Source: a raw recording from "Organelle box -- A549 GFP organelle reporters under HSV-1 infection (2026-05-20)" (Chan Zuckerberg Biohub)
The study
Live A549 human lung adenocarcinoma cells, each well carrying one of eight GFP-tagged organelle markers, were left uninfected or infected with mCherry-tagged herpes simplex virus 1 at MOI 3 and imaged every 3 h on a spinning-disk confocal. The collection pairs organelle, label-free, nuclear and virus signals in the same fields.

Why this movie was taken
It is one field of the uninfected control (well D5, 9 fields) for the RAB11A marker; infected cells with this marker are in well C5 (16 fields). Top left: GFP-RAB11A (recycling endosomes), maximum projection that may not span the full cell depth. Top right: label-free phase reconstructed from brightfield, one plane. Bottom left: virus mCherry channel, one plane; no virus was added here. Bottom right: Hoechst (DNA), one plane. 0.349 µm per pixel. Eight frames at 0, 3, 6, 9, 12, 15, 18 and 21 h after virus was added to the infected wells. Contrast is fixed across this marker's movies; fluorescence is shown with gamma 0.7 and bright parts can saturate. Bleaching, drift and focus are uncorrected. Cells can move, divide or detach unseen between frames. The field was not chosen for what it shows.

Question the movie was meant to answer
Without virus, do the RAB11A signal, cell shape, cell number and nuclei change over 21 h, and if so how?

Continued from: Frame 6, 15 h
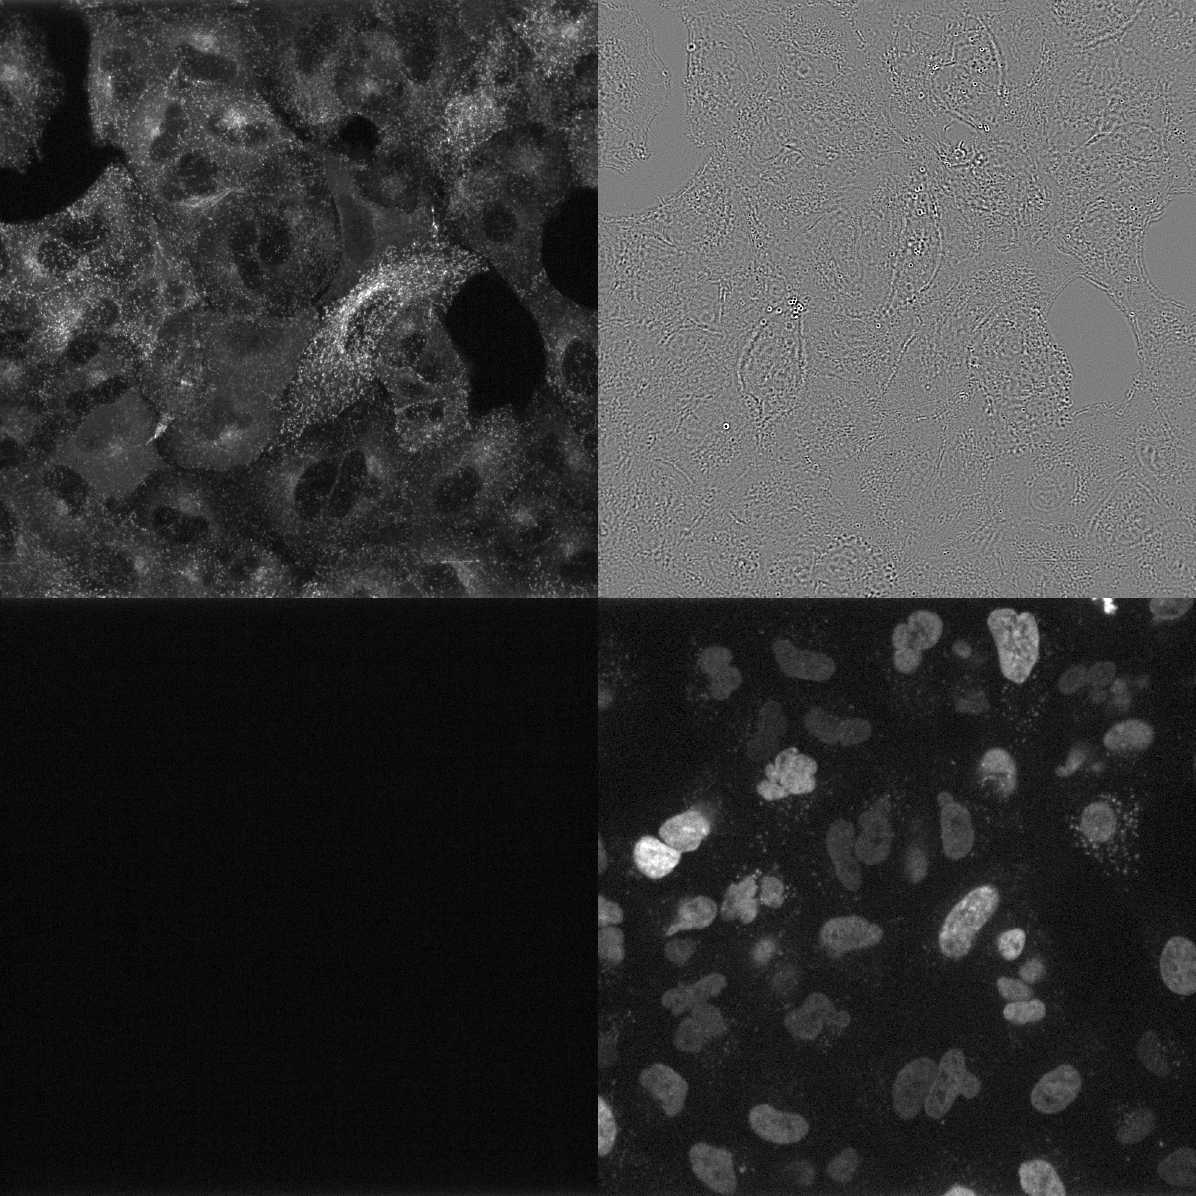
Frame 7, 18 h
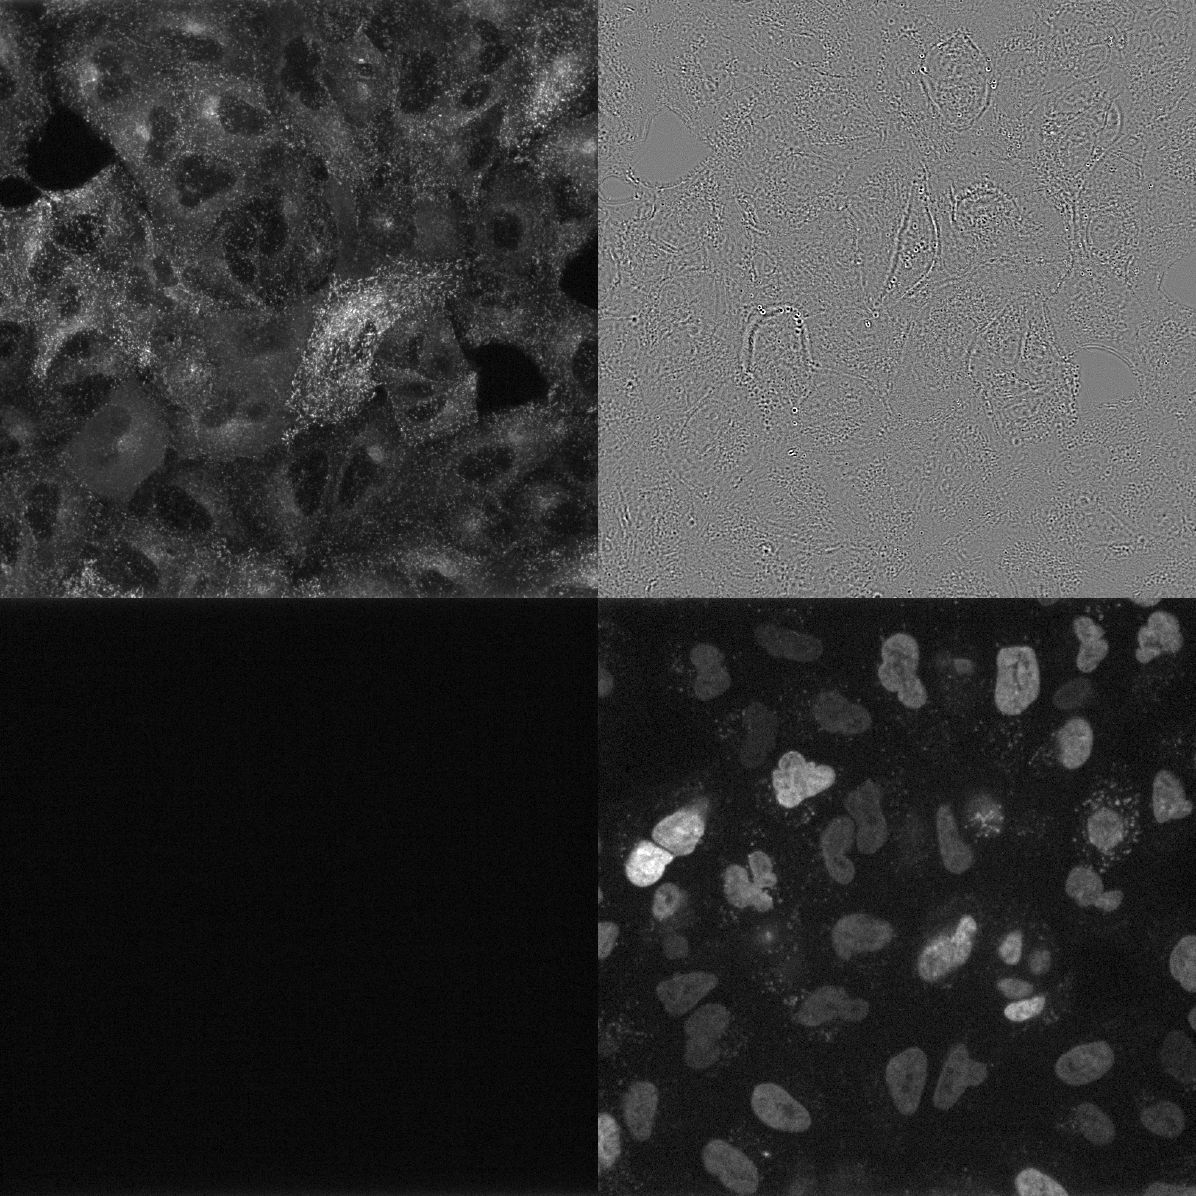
The uninfected cells keep closing the sheet, and a recent division is likely at its edge. Both the left and central-right gaps have shrunk to less than half their 15 h area as their borders spread inward. The condensed chromatin at the top edge is gone, and two similar lobed nuclei now lie near there. These may be its daughters, favouring mitosis over death, but either could have moved in.

At the centre right, a blurred nucleus carries a cluster of bright Hoechst dots that could pass for condensing chromosomes. Dots overlying a nucleus partly out of the plane are the likelier reading: a nearby nucleus already had such a cluster at its edge at 12 and 15 h, and the dots coincide with a RAB11A focus, where other organelles also gather near the centrosome. Early mitosis is not excluded.

The strongly punctate cell has shortened, its nucleus has become constricted, and RAB11A has spread from the dense band through the cell body. The four nuclei beside it persist. Left of centre, nuclear bodies that looked separate now form one lobed nucleus, so single-plane counts can overstate nuclear number.

Hoechst-positive cytoplasmic dots now surround many nuclei. They were present around one upper-right nucleus from the start and have become steadily more numerous. Mitochondrial DNA, dye in lysosomes or mycoplasma could explain them. The mCherry channel stays empty.

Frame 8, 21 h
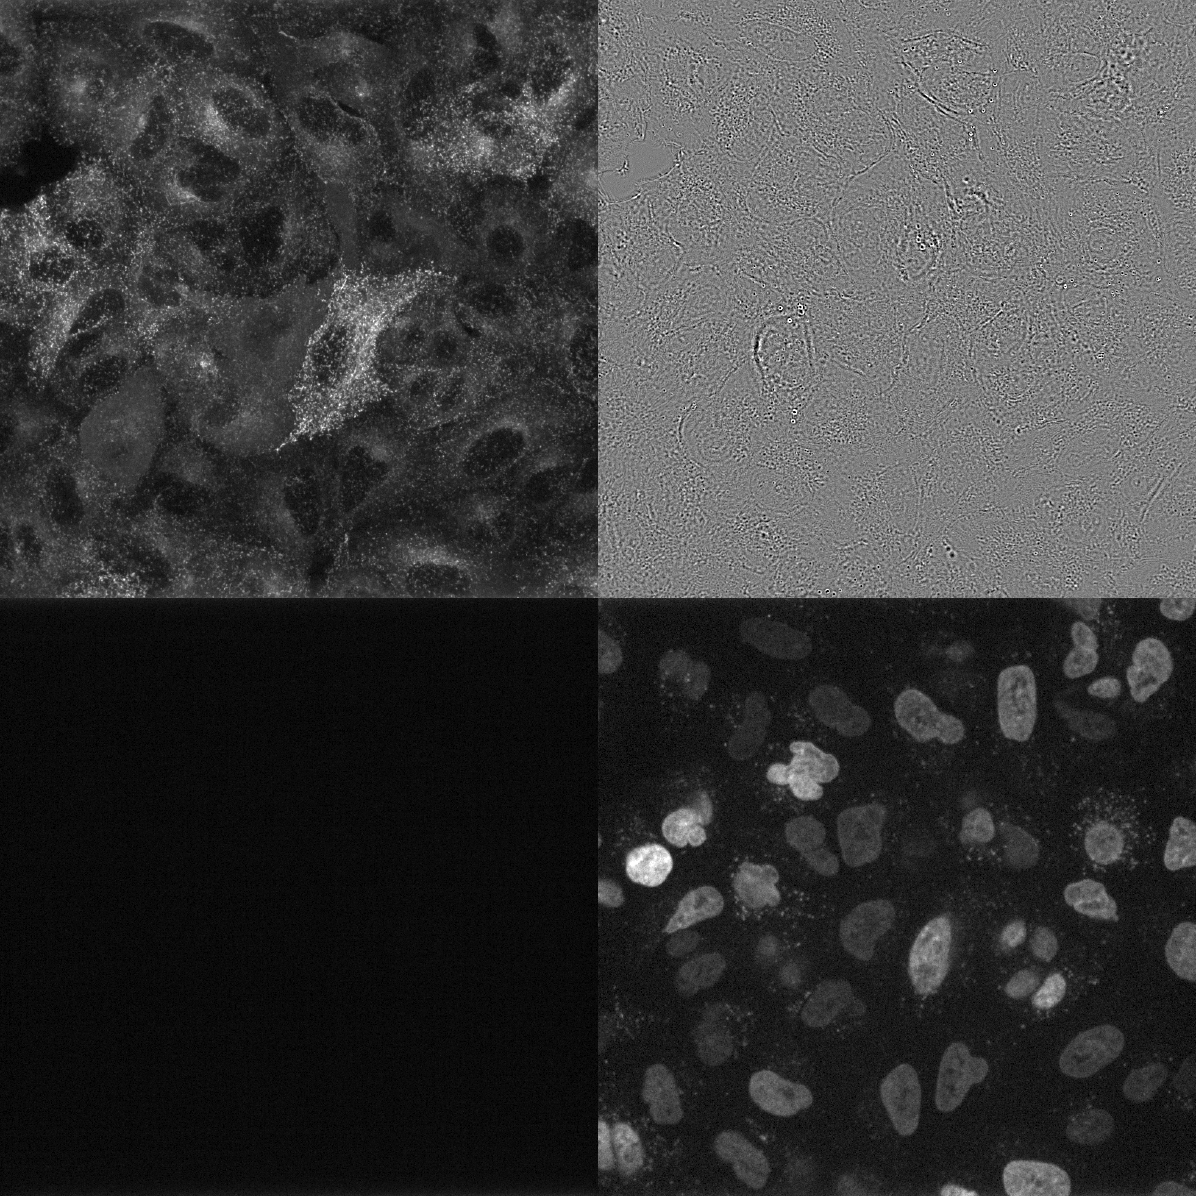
The uninfected cells have almost completed the sheet: spreading neighbours have closed the right gap and reduced the central-right gap to a slit, leaving one shrinking gap at the left and less than 1% of the field bare.

Where dots overlay a blurred nucleus at 18 h, a small smooth nucleus with dots beside it and a dimmer neighbour now lie, so no condensed chromosomes are visible there. In the left-centre raised cell, two DNA bodies are again similarly visible. Two were there from 0 h, and the lower one had only faded toward the limit of visibility by 18 h, probably as it left the focal plane; this is a persistent pair, not a new division or fragmentation. At the upper right, a small DNA body lies within crumpled, granular cell material, possibly a dying cell.

The strongly punctate cell has tapered into a tail and its nucleus is oval again, so the constriction was reversible or a tilted view. The four nuclei beside it persist.

Over 21 h, cells multiplied and flattened, while RAB11A stayed punctate, reorganising cell by cell. Its mean signal per covered area fell only about 13%, mostly in the first 6-9 h, and its brightest structures dimmed by about a quarter; spreading or bleaching could account for this. Nuclear abnormalities persisted with an empty mCherry channel, so neither they nor crowding alone would indicate infection.

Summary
These virus-free A549 cells spread, migrate and proliferate until an island with loose neighbours becomes a nearly continuous sheet; bare substrate falls from about a third of the field to under 1%. RAB11A cycles between cytosol and membrane, marking endosomes that, in other cells, return receptors and integrins to the surface. At 0 h many cells carry puncta, some with a juxtanuclear focus. By 3 h rounded cells are flattening. By 6 h several single nuclei have been replaced by pairs, and the strongly punctate cell has polarised with RAB11A at its tip. Mitosis is best supported at 9–15 h: chromosomes condense at 9 h, and a rounded cell with a chromatin bar at 12 h gives way to two smooth nuclei in spread cytoplasm by 15 h. Its diffuse RAB11A is then replaced by puncta, fitting endosome reassembly. Between 15 and 21 h, spreading cells close most gaps. The punctate cell's RAB11A gathers into a juxtanuclear band at 15 h and spreads again by 18 h, while lobed and multiple nuclei persist.

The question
The movie answers partly. Cell shape and number clearly change: 0, 12 and 21 h show flattening and crowding, and in-plane DNA bodies rise from roughly 35 to 60. Division contributes (12–15 h), but so does immigration, and lobed or multiple nuclei make this an unreliable cell count. Nuclei change through division and reshaping, but abnormal forms exist from 0 h and persist. Typical nuclear Hoechst brightness falls by more than half while the summed nuclear signal falls only about 18%, so dye shared among more nuclei, with some bleaching, is likelier than a change in chromatin. RAB11A changes cell by cell (6, 15, 21 h). Its mean per covered area falls about 13%, mostly by 6–9 h, and its punctate contrast about 18%; three other fields of this well drift the same way, by 2–13% and 5–14%. Spreading, bleaching and focus could explain this. One infected field differs: mCherry appears by 9 h, cover is lost and RAB11A contrast rises. One control well at 3 h intervals cannot establish rates or typical behaviour.

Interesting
1. The strongly punctate cell and a left-central, largely diffuse cell keep contrasting RAB11A patterns from 6 to 21 h, local contrast staying about twofold higher in the punctate one. They may differ in expression, RAB11A activation or GFP cleavage. The persistence is clear, the cause unknown. Photobleaching recovery, GFP immunoblotting of sorted cells and transferrin recycling would test this.

2. Beside the punctate cell, two nuclei at 0 h give way to three DNA bodies at 6 h and four small nuclei from 12 to 21 h. At 9 h only the lower nucleus is condensed, as two masses in two small rounded bodies, and RAB11A-rich lines later separate nuclei. Ordinary division of one closely packed cell therefore fits best, with moderate confidence; the upper pair may be one binucleate cell. Imaging every few minutes in three dimensions, with membrane, centrosome and histone markers, would decide.

3. Hoechst-positive dots surround an upper-right nucleus from 0 h. Across the field, detected dots outside nuclei rise about fivefold by 21 h, far more than cell cover; they also increase, two- to threefold, in three other control fields. The increase is clear; mitochondrial DNA, lysosomal dye or mycoplasma could explain it. Mycoplasma PCR and co-staining for mitochondria and lysosomes would separate these.

